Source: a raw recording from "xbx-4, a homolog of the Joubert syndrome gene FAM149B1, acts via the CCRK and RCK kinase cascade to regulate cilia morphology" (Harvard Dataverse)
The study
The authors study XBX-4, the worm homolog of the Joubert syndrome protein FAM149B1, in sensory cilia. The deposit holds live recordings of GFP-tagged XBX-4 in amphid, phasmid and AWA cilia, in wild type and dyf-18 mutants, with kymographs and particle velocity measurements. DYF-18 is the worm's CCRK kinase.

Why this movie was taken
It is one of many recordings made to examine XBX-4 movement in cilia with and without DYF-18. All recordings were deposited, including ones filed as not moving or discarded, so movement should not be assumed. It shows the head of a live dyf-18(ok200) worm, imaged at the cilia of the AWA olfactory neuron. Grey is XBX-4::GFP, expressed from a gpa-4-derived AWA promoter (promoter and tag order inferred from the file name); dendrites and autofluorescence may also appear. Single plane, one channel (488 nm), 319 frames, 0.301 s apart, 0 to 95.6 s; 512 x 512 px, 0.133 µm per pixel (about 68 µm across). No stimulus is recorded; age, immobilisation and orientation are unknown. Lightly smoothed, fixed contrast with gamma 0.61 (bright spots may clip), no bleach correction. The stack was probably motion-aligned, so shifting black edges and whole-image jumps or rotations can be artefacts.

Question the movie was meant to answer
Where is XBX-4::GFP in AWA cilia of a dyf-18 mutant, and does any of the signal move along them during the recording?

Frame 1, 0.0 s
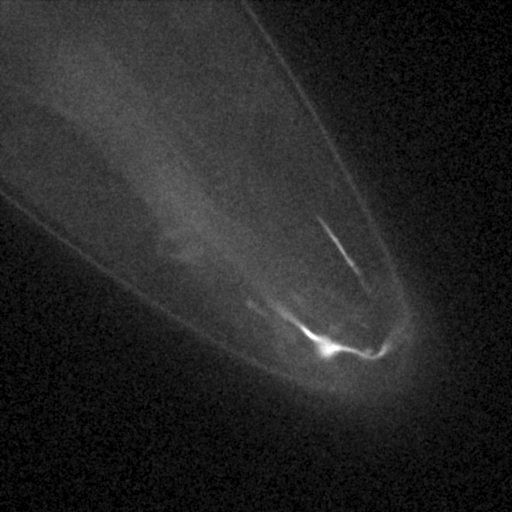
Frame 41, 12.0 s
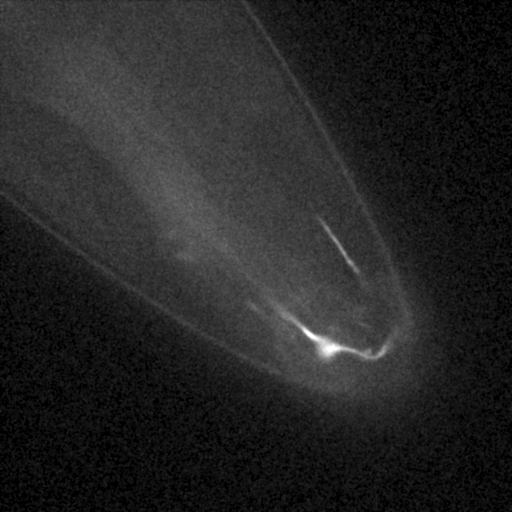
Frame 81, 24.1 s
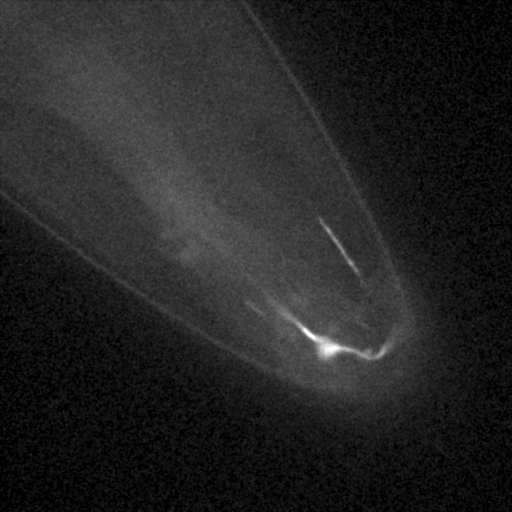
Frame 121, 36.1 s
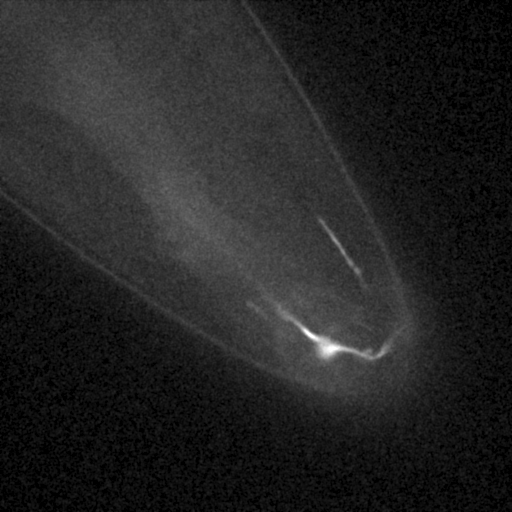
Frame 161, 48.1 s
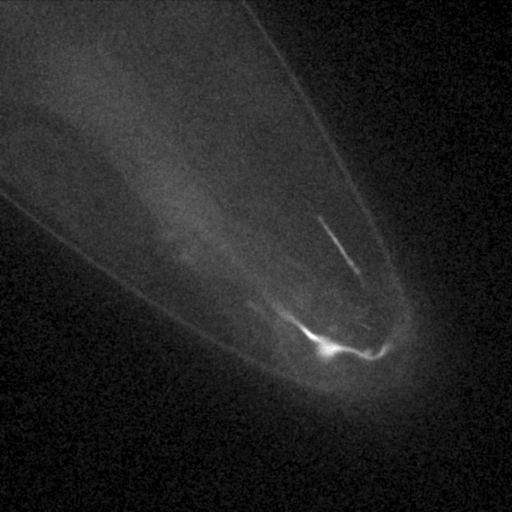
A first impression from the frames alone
XBX-4 packets run rearward only, about twice as fast as in the curved process. Seen: packets travel away from the nose at about 1.25 to 1.5 µm/s in every interval, with no detectable nose-ward traffic, while trains in the curved process go outward at about 0.6 to 0.7 µm/s. No swelling like the main neuron's is seen at its nose-ward end. Known: OSM-3 alone drives distal IFT at about 1.2 to 1.3 µm/s in worm channel cilia, and loss of the DYF-18/DYF-5 pathway lengthens cilia. Inference: it may be the distal limb of an overlong AWA cilium folded back near the nose, carrying XBX-4 in an OSM-3-only zone. The alternative, dynein transport of XBX-4 in the partner AWA dendrite, would also be notable, because a one-way flow of ciliary cargo toward the soma needs explaining.

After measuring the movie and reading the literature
Cilium cargo speeds up in folded-back cilia
In a worm lacking the kinase DYF-18, the ciliary protein XBX-4 moved rearward along a thin process in the head about twice as fast as it moved outward along a nearby cilium, probably because the thin process is the far part of an overlong cilium that has bent back, as two of three other mutant movies suggest.

First, what is missing: the main movie does not show the straight process joined to any cilium, and no base marker, z-stack, motor tag or motor mutant is available. What follows about identity is inference from sister movies.

A wild-type AWA ends in a branched, tree-like cilium; loss of DYF-18 elongates cilia. Here a curved process runs from a bright AWA swelling toward the nose, and a thin straight process lies about 6 µm beyond its visible end. XBX-4 packets go outward in the curved process at 0.60 µm/s and away from the nose in the straight one at 1.35 µm/s, in 6 of 6 time windows. Four parallel background lines show no bias (tracks). The reader's speeds and main direction are right. 'Rearward only' is not established: injected reverse traffic is distinct only from about 35-50% of forward amplitude, and the weakest window has an energy ratio of just 1.30. End segments of the process gave other, poorly supported speeds.

Of four dyf-18 movies, one (dyf-18_004) shows a cilium traced from near its base round a U-turn and back toward the body. Base-to-tip trains run at 0.60-0.75 µm/s, then accelerate to 1.80 µm/s over about 5 µm, with visibly bending tracks. The rise comes before a bright blob that interrupts the line. A second (dyf-18_018) gives 0.65 then 1.6 µm/s, with the join hidden. The third is the present movie, with unconnected processes. The fourth (dyf-18_035) resolved no motion. Of two wild types, wt_047 gives 0.35-0.5 µm/s near the base, with tracks that may steepen by eye; wt_089 was untestable. A fast zone therefore cannot be assigned to DYF-18 loss.

The best reading is a recurved distal limb carrying outward traffic (about 75%). Retrograde dendritic transport, known in AWA for ODR-10, remains possible (about 13%), and retrograde IFT less so (about 8%). Outward energy dominates about tenfold in dyf-18_004, but its far limb tolerates 30% injected reverse traffic with little change, so some retrograde traffic may exist there. Projection only lowers apparent speeds, and three-frame averaging affects dyf-18_004 alone; neither makes directed tracks.

Kinesin-II giving way to OSM-3 would explain slow then fast but is untested. The nearest opened paper, PMC9391949, describes elongation and says AWA lacks clear segments; what may be new is the speed change along such a cilium. The authors deposited AWA velocities, and neither their paper nor the 2019 one could be opened.

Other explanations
1. Dynein transport in the partner AWA dendrite (~13%). For: rearward and fast; robust retrograde dendritic ODR-10 movement is reported in AWA (PMC11593760); continuity to a cilium is not seen in the main movie. Against: thin process fading at both ends without a swelling; comparable fast rearward traffic is seen in a limb that is traced as cilium in dyf-18_004. The dyf-18_035 dendrite shows no coherent movement, but no motion was resolved anywhere in that movie, so this has no positive control and carries little weight.
2. Retrograde IFT in a cilium whose base lies to the rear (~8%). For: retrograde IFT is fast (established knowledge), and the reverse-traffic tests are insensitive. Against: outward trains should then dominate in the opposite direction, as they do in dyf-18_004 and dyf-18_018 (ratios 9-10 and 3-7).
3. Another process, e.g. a branch or another cell expressing the promoter (~3%): not tested.
4. Artefact (<1%). Drift, bleaching and alignment would affect parallel lines too; these are balanced. Single-plane projection can only lower apparent speed, so tilt could contribute to the slow value; producing 0.65 from 1.8 µm/s would need about 69 degrees of tilt over more than 10 µm, which should defocus. Averaging of three raw frames applies only to dyf-18_004 (about 0.5 µm of blur at 1.8 µm/s) and cannot make directed tracks; the main movie is not averaged. The excerpt is the full movie.

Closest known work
Nearest opened: PMC9391949 (opened), same group, same dyf-18 allele. Same: CCRK/RCK loss elongates cilia, AWA included. It says AWA cilia 'lack clearly demarcated middle and distal ciliary segments'. Differs: morphology only. Left as possibly new: a slow-to-fast change of XBX-4 speed along a traced dyf-18 AWA cilium (1 movie, supported by 1 more with a gap).
PMC11593760 (passages): OSM-6 movement in AWA seen only in the primary stalk and very rarely in thin branches; retrograde ODR-10 in AWA dendrites. Not dyf-18, not XBX-4.
PMC7018031 (passages): kinesin-II mostly at base and transition zone, OSM-3 gradually taking over toward the tip. Same slow-to-fast logic, other cilia.
PMC3555962 (abstract only, not opened): both motors in the middle segment, OSM-3 alone and faster distally in amphid channel cilia.
PMC3965213 (passages): wild-type AWA cilia are tree-like.
PMC13126320 (passages): AWA cilia changed in xbx-4 mutants; no transport in the passages read.
PMC11043347 (one uninformative passage).
PMC6482063 (Maurya 2019, AWA in CCRK/MAK mutants; cited): not in the open collection; it may already describe curled AWA cilia or AWA IFT speeds. From memory only: Yi et al. 2018 on DYF-5/DYF-18 and kinesin-2 motility.

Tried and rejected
Went against, or failed: (a) whole-movie scan of dyf-18_018 gave 0.2-0.5 µm/s with poor directionality at 8-16 µm, spoiled by focus steps; frames 1-115 resolved the limb, but 6-12 µm of the scanned path stayed unresolved. Frames 150-330 still gave outward ratios, 3.90 and 2.08. (b) Windows on the blob in dyf-18_004 return no value, and the first ~4 µm are unresolved; a brightness step at ~43 s was avoided by analysing before and after, which agree except 1.7-2.0 against 1.75-1.85 in the far limb. (c) Reverse-traffic injection in the dyf-18_004 far limb is insensitive: 30% injection leaves the ratio at 7.6, and the uninjected limb already has a tiny reverse maximum at -1.70 (c 0.06), so weak retrograde traffic is possible. The proximal part is more sensitive (20% lowers 9.4 to 3.8). (d) wt_047 'upper' path ratio 0.91, dyf-18_035 0.92-1.09, wt_089 0.92-1.13: no net direction resolved; not counted as absence. (e) Main straight process: end windows differ from 1.35. (f) A Fourier script failed, rerun in a check. Searches found no report of speed zones in dyf-18 AWA cilia.

